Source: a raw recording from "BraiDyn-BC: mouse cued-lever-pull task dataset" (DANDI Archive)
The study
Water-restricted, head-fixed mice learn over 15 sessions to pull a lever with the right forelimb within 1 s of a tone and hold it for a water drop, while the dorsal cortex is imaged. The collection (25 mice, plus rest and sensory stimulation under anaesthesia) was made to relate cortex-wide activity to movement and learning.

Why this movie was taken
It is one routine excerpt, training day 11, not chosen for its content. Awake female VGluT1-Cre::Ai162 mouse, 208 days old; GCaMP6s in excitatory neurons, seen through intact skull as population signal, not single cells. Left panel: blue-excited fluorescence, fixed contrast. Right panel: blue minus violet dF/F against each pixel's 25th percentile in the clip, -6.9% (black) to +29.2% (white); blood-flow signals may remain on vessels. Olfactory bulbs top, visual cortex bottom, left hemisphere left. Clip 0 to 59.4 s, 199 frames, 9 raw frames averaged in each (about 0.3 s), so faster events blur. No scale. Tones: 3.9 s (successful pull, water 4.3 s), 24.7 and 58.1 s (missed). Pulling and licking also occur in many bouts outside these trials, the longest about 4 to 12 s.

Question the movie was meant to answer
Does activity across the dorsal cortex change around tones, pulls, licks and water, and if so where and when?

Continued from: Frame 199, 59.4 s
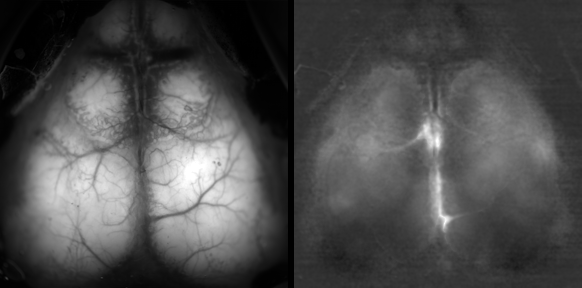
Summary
The dorsal cortex works here as linked bilateral networks of excitatory neurons, probably coordinated by thalamic input, callosal connections and arousal. It repeatedly passes through a sensorimotor trough (3.0, 25.5, 29.7, 57.9 s), a burst across frontal, face and limb areas, and a contraction to paired limb or trunk somatosensory patches. The rewarded trial follows this course, peaking at 4.8 to 5.1 s with limb activity fading until about 10.5 s, but so do bursts without tone or water, near 15.6, 21.0, 26.4, 30.6, 33.0, 36.9, 40.2, 44.1, 48.6 and 51.6 s. Each accompanies a lick and lever-pull bout that the sensors record, and sensorimotor activity tracks body movement (r about 0.8).

A second network joins medial frontal and whisker cortex (19.2 s) and surges at 24.6, 32.4, 42.6 and 53.4 s, too strongly for the tiny brain shifts to explain. Retrosplenial cortex sometimes stays raised as lateral areas fall (28.8, 57.6 s). Visual cortex is partly independent, with the right side strongest from 46.8 to 48.3 s during stillness. The sinus flares as licking starts, probably through movement-linked venous change.

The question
Yes for licking and pulling together; not resolved for tone and water. As a bout starts, sensorimotor cortex leaves a low state and rises in both hemispheres, peaking on average about 0.9 s after the first lick, with limb areas often stronger on the right, and the limb patches fade last. This happens with or without a tone. Licks and pulls nearly always coincide, so their shares cannot be separated. In the rewarded trial the rise is present by 4.2 s, before water at 4.3 s, and its first part precedes the tone; pull, licking and reward then overlap. The missed tones differ: a frontal-whisker surge at 24.6 s then a trough at 25.5 s, versus right-biased whisker activity at 58.8 s and a broad rise at 59.1 to 59.4 s with a late pull. Three of the four large surges lack a tone. A tone effect is still possible: in a clip from another mouse that missed every tone, frontal and whisker activity fell by about 8% roughly 1.2 to 1.5 s after most of them. Many aligned trials are needed.

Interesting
The olfactory bulbs rise as a sensorimotor burst contracts (22.5, 27.9, 40.8, 49.5 s), lagging it by about 1 s. This could mean that sniffing resumes after movement. I am fairly sure of the tendency, but not of its cause. Simultaneous respiration recording, and blocking airflow through one nostril, would test it.

Medial frontal and whisker cortex surge together within 0.3 to 0.6 s, twice as a pull and lick bout opens (32.4, 53.4 s) and twice without one. Similar co-activation occurs in this mouse at rest with no tones, and tones and spontaneous events can both trigger brief whisking with a body twitch in other mice (PMC13326863). The surges could be whisking, startle or arousal events. I am fairly sure they are neuronal, but not of their trigger. Unaveraged frames, whisker and pupil video, and a GFP control mouse would separate these.

Right visual cortex stays at the display ceiling from 46.8 to 48.3 s as the left fades, after both sides switch on together at 45.6 s. It could reflect left-eye input, an eye movement or spontaneous activity. I am sure of the asymmetry in this event, but not of its origin. Eye tracking, retinotopic mapping and recording in darkness would test it.

